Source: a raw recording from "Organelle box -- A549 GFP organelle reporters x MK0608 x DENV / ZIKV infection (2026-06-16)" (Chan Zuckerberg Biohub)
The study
Live human lung adenocarcinoma cells (A549), each well carrying one GFP organelle marker and one mCherry virus reporter, are filmed uninfected or infected with dengue or Zika virus, with MK-0608 (an inhibitor of viral genome replication) or its solvent DMSO.

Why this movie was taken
It is one of 16 fields of well C3, dengue virus with DMSO, the infected arm without drug. Companion wells with this marker are uninfected or drug-treated (30 uM). Top left: GFP-G3BP1, a stress granule marker. Top right: label-free phase, one plane. Bottom left: mCherry pAL40, a dengue infection sensor; from general knowledge, such sensors are anchored in the endoplasmic reticulum and are designed to enter the nucleus when cut by the viral protease. Bottom right: merge, GFP green, mCherry magenta. Spinning-disk confocal, 0.353 µm per pixel; four frames, at 0, 6, 12 and 18 h after the first. Filming began a few hours after virus was added; dose not given. GFP is a maximum projection that may miss part of the cell depth. Gamma is 0.7, bright parts can saturate, and bleaching, drift and focus are uncorrected. Cells may move, divide or detach between frames; fields may overlap.

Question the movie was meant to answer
Do the distributions of G3BP1 and the virus sensor, and the cells' appearance, change over 18 h in this condition, and if so in which cells and when?

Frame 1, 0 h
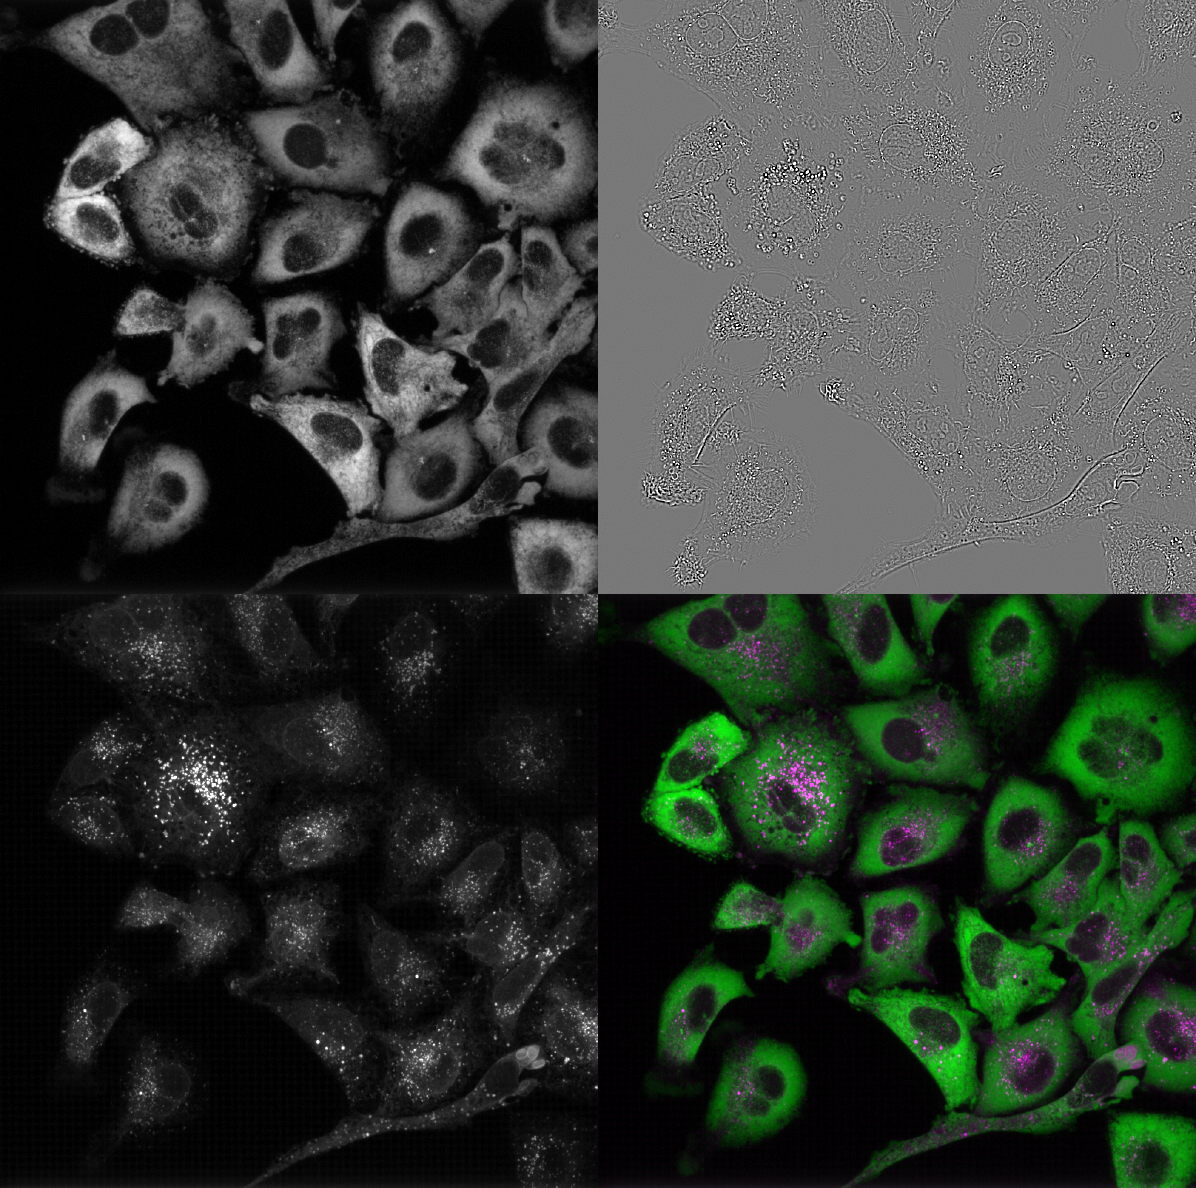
These A549 cells are being used to ask when dengue replication takes hold and whether it triggers a stress response. G3BP1 is an RNA-binding protein that normally stays dispersed in the cytosol. When translation initiation stalls, it condenses with the released mRNAs into stress granules. Dengue translates and copies its RNA at the endoplasmic reticulum, where its NS2B-NS3 protease should cut the sensor and send mCherry into the nucleus. In other work, flaviviruses often restrain stress granule assembly, so infection need not produce granules. No drug blocks replication in this well.

At this early stage, the cells show no clear sign of productive infection. G3BP1 is smooth through the cytoplasm and low in the nuclei; the few tiny bright specks do not amount to a granule response. The sensor forms a faint reticular and nuclear-rim signal, as expected for an ER anchor, plus many perinuclear puncta. Nuclei remain mostly dark, so little cleavage is evident, although virus may already be inside. The puncta are probably lysosomes, where mCherry resists degradation, and are most prominent in one large, vesicle-rich cell. An elongated cell has a bright sensor patch beside its dark nucleus, which is not nuclear entry. Most cells are spread and attached, several with two or lobed nuclei, and expression of both reporters varies between cells.

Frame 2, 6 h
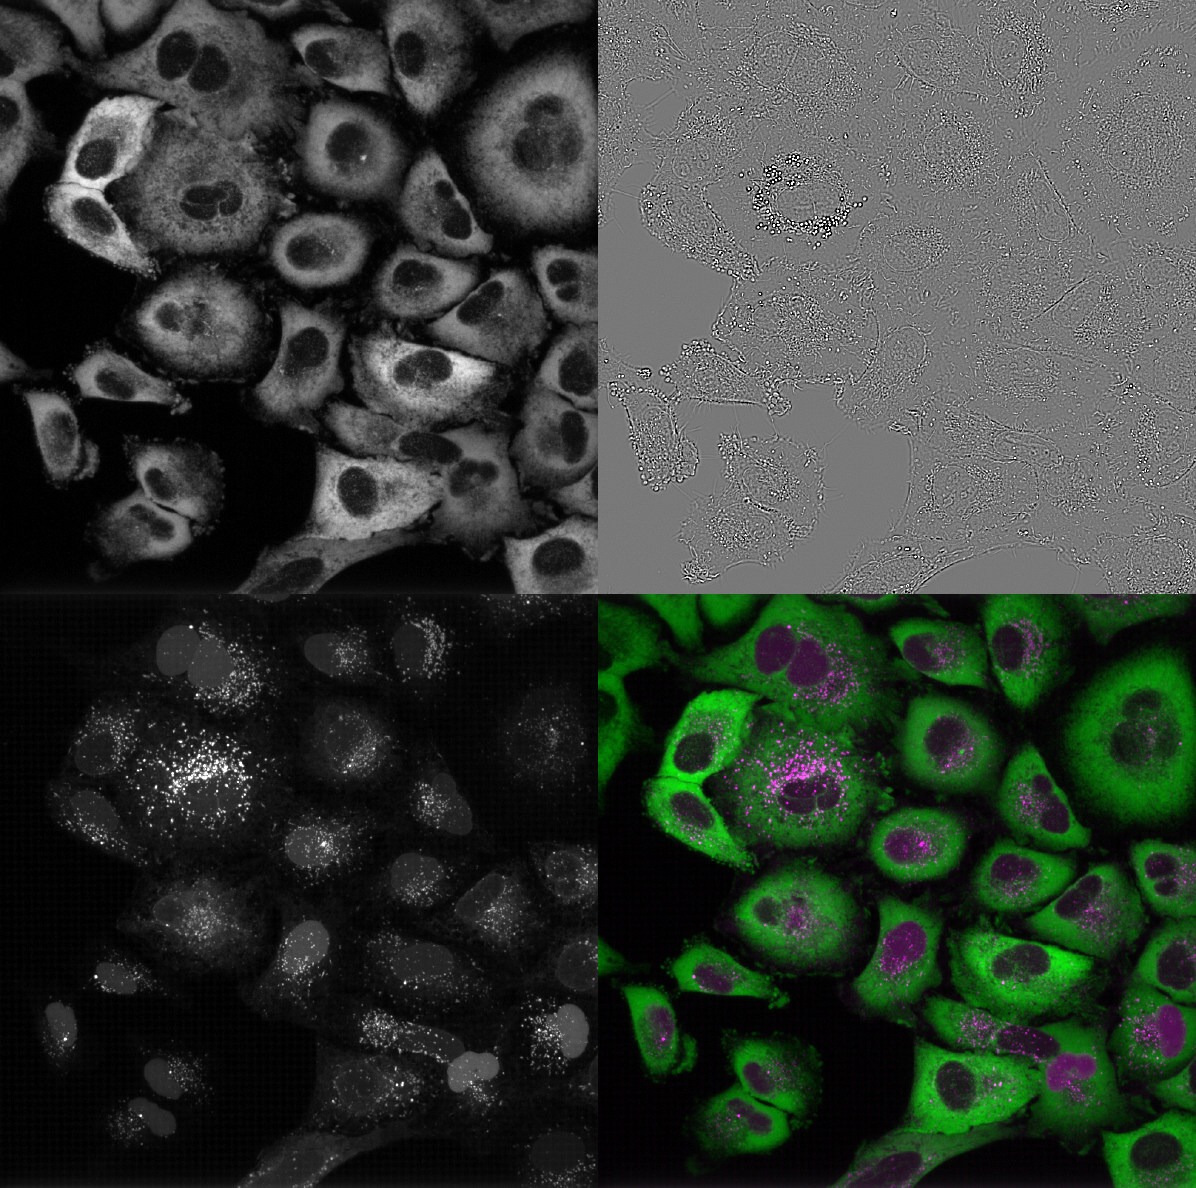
Dengue protease has probably become active in many of these cells, marking the start of viral protein production in the population. The sensor now fills some nuclei strongly and many weakly, where most were dark at 0 h. Cleavage would free mCherry from its ER anchor for nuclear import, whereas lysosomal turnover alone would not produce this smooth nuclear signal. Uninfected companion fields show no comparable filling at this time, which argues against cleavage that needs no virus. In another ER-anchored dengue reporter, nuclear entry began about 8 h after infection (PMC9640912), broadly the same early phase.

The response is uneven. A cell with a lobed nucleus and its neighbour have the strongest nuclear signal, many nuclei are weaker, and the large vesicle-rich cell and the very broad multinucleate cell remain mostly dark. These differences could reflect when virus entered, how fast it replicates or how much sensor each cell makes; a few cells at the left edge carry no detectable sensor, so their infection cannot be read. Both nuclei of one binucleate cell fill similarly, as expected from a shared cytoplasm.

G3BP1 stays dispersed, even in cells with bright nuclei; isolated specks, already present earlier, do not make a stress granule response. Most cells remain attached and spread, so sensor cleavage precedes any obvious damage.

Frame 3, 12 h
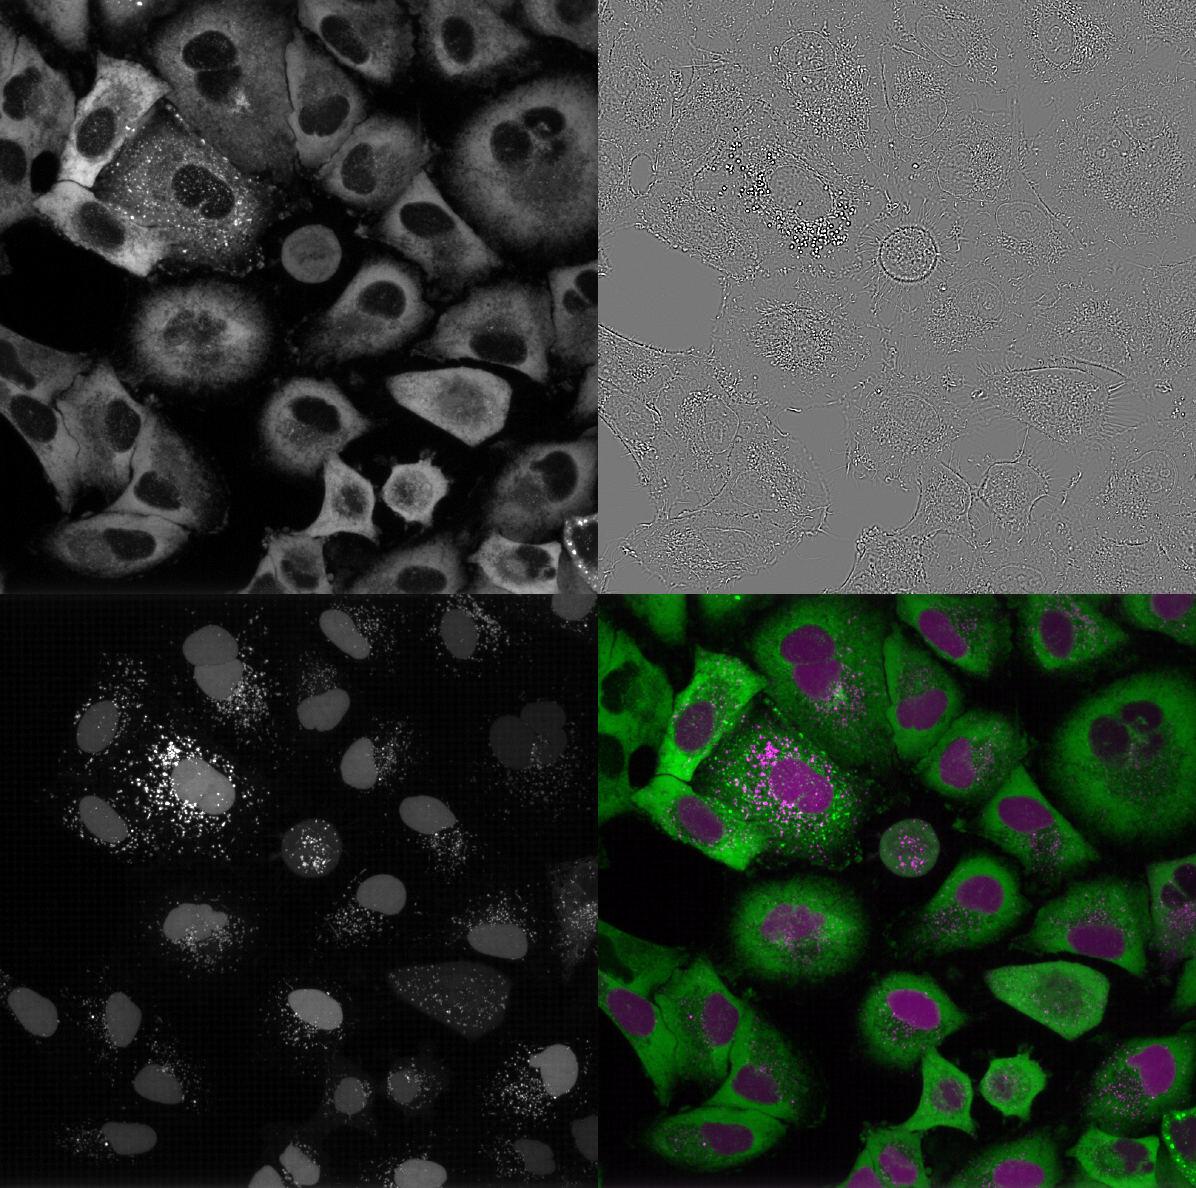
Sensor cleavage has now spread to most interphase cells that carry the sensor, suggesting that viral protease activity has built up across the population. Nearly nine in ten measured nuclei are clearly filled with mCherry, and the reticular cytoplasmic signal has faded as expected if anchored sensor is being cut. The very broad multinucleate cell still lags, with only a faint nuclear signal. Some left-edge cells lack sensor in nucleus and cytoplasm alike, so they report nothing about infection.

The large vesicle-rich cell has changed most. Its dark nucleus has filled with sensor, and its G3BP1 has gone from smooth to many cytoplasmic foci, mostly separate from the sensor puncta. These are probably stress granules, formed as translation initiation stalled, perhaps after viral RNA was sensed. A cell at the lower right edge also has bright foci, and the binucleate cell, among the early ones to fill, has gathered G3BP1 into a patch beside its nuclei. Most sensor-positive cells keep G3BP1 dispersed, so cleavage alone does not predict granules. That need not mean normal translation: in other cells dengue represses host initiation while suppressing granules and eIF2α phosphorylation (PMC5225315).

A round cell with retraction fibres has sensor throughout rather than in a nucleus, and a central bar that excludes G3BP1 is probably its metaphase plate. A polygonal cell with similarly diffuse sensor may also be dividing. Widespread death is not evident.

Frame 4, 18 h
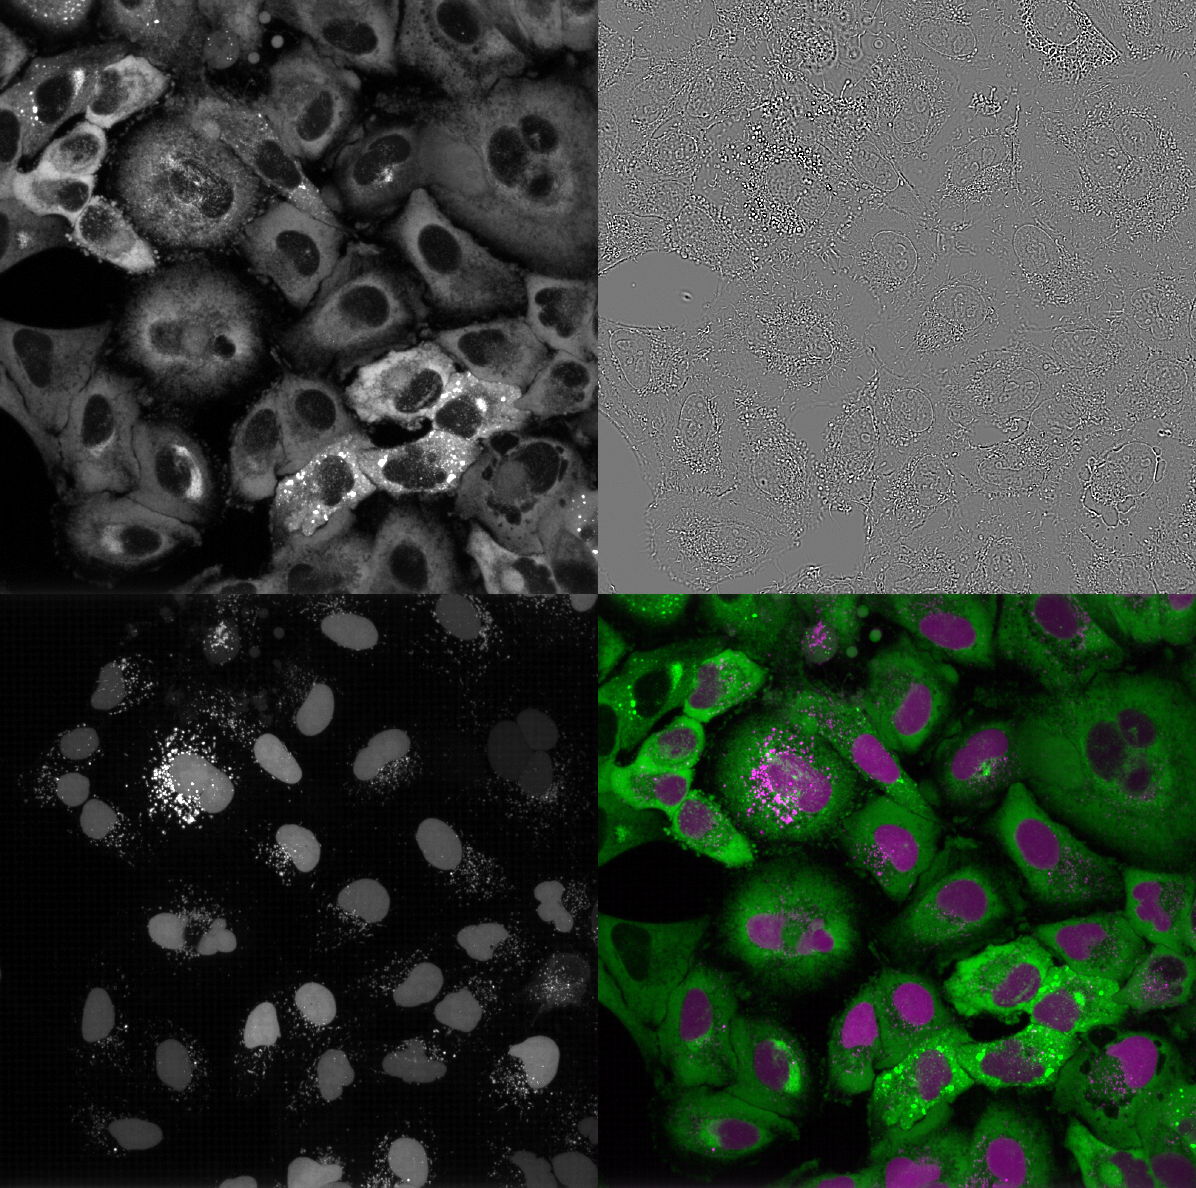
Stress granule-like assembly has become more common but remains patchy, while sensor cleavage stays widespread. In a cluster of four neighbouring G3BP1-rich cells with sensor-filled nuclei, three now have many bright cytoplasmic foci and the fourth keeps G3BP1 mostly smooth. The upper two are probably daughters of the polygonal cell, yet only one carries prominent foci, so sisters can differ. Translation initiation may have stalled in the three, although their compact, G3BP1-rich state may also favour condensation.

The large vesicle-rich cell has gone the other way. Its bright foci have fallen from about 50 to about 12 while its nucleus keeps the sensor, so assembly appears reversible; fine G3BP1 strands now lie over and beside the nucleus. In hepatitis C infection of interferon-treated cells, stress granules cycle as eIF2α phosphorylation is opposed by GADD34 (PMC4996823); something similar may happen here, but no signalling is reported.

Other cells gather G3BP1 into a patch or crescent beside the nucleus, possibly near remodelled ER. Several cells without detectable sensor, at the upper left, also have foci or a patch; the missing signal reflects absent reporter rather than absent infection.

One strongly sensor-positive cell has developed large vacuoles. The binucleate cell, among the early ones to fill with sensor, is no longer recognisable, and a rounded body with blebs lies where it had been. It has probably died, though its loss fell between frames. Most cells stay attached.

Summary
In these A549 cells, dengue protease should release mCherry from its ER anchor for nuclear import, while G3BP1 condenses into stress granules when translation initiation stalls. At 0 h nuclei were mostly dark to the sensor and G3BP1 was dispersed. By 6 h many nuclei contained sensor, with large differences between cells, and by 12 h most nuclei of sensor-bearing cells did, suggesting that protease activity had spread across the population. The G3BP1 response came later and stayed local. At 12 h foci appeared in the large vesicle-rich cell and in one cell at the lower right edge; by 18 h they filled three of four neighbouring G3BP1-rich cells and a few others, but had largely dispersed in the vesicle-rich cell. Some cells instead gathered G3BP1 into a patch beside the nucleus. A rounded cell at 12 h was probably in metaphase. Most cells remained attached, although by 18 h one was vacuolated and a binucleate cell that had filled early was gone, with a blebbing body in its place.

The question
Yes, both distributions change, on different schedules and in different cells. The sensor becomes nuclear in many cells between 0 and 6 h and in most by 12 h; the broad multinucleate cell remains weak, and some left-edge cells carry no detectable sensor and cannot be scored. G3BP1 forms many foci in a minority of cells at 12 and 18 h, while most sensor-positive cells keep it dispersed. Appearance changes little apart from mitotic rounding, vacuolation and probable local death. The movie answers the descriptive question clearly for the sensor and partly for G3BP1, because six-hour gaps could miss brief granules.

Three uninfected companion fields, with and without drug, show neither widespread nuclear filling nor cells full of scattered foci, so both changes are associated with infection. In one infected MK-0608 field, filling came later: about 45% of measured nuclei at 12 h and 66% at 18 h, against 86% and 82% here, and a few cells still had foci at 18 h. Drug-sensitive replication therefore probably speeds sensor entry, but the foci are not clearly tied to it, and single fields per condition cannot settle either.

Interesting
First, the vesicle-rich cell gains foci by 12 h and largely loses them by 18 h while its nucleus keeps sensor. Granules may cycle during infection; I am fairly confident of the loss, less so of the cause, since dengue in other cells blocks eIF2α phosphorylation and granules (PMC5225315). Imaging every few minutes with an eIF2α phosphorylation readout, or in PKR-knockout cells, would test this.

Second, the four-cell cluster probably descends from two G3BP1-rich cells seen at 6 h, yet only three cells have many foci. Inherited G3BP1 level or stress state may favour condensation but does not decide it: one of two probable sisters stays smooth, as do the G3BP1-rich cells at upper left, some apparently recently divided. Lineage is moderately certain; denser tracking and endogenously tagged G3BP1 would test it.

Third, G3BP1 crescents beside nuclei at 18 h differ from scattered foci. They could mark replication sites, crowded cytoplasm or aggregates. The pattern is clear, its meaning speculative; staining for dsRNA, NS3, ER and eIF3, plus photobleaching, would separate these.

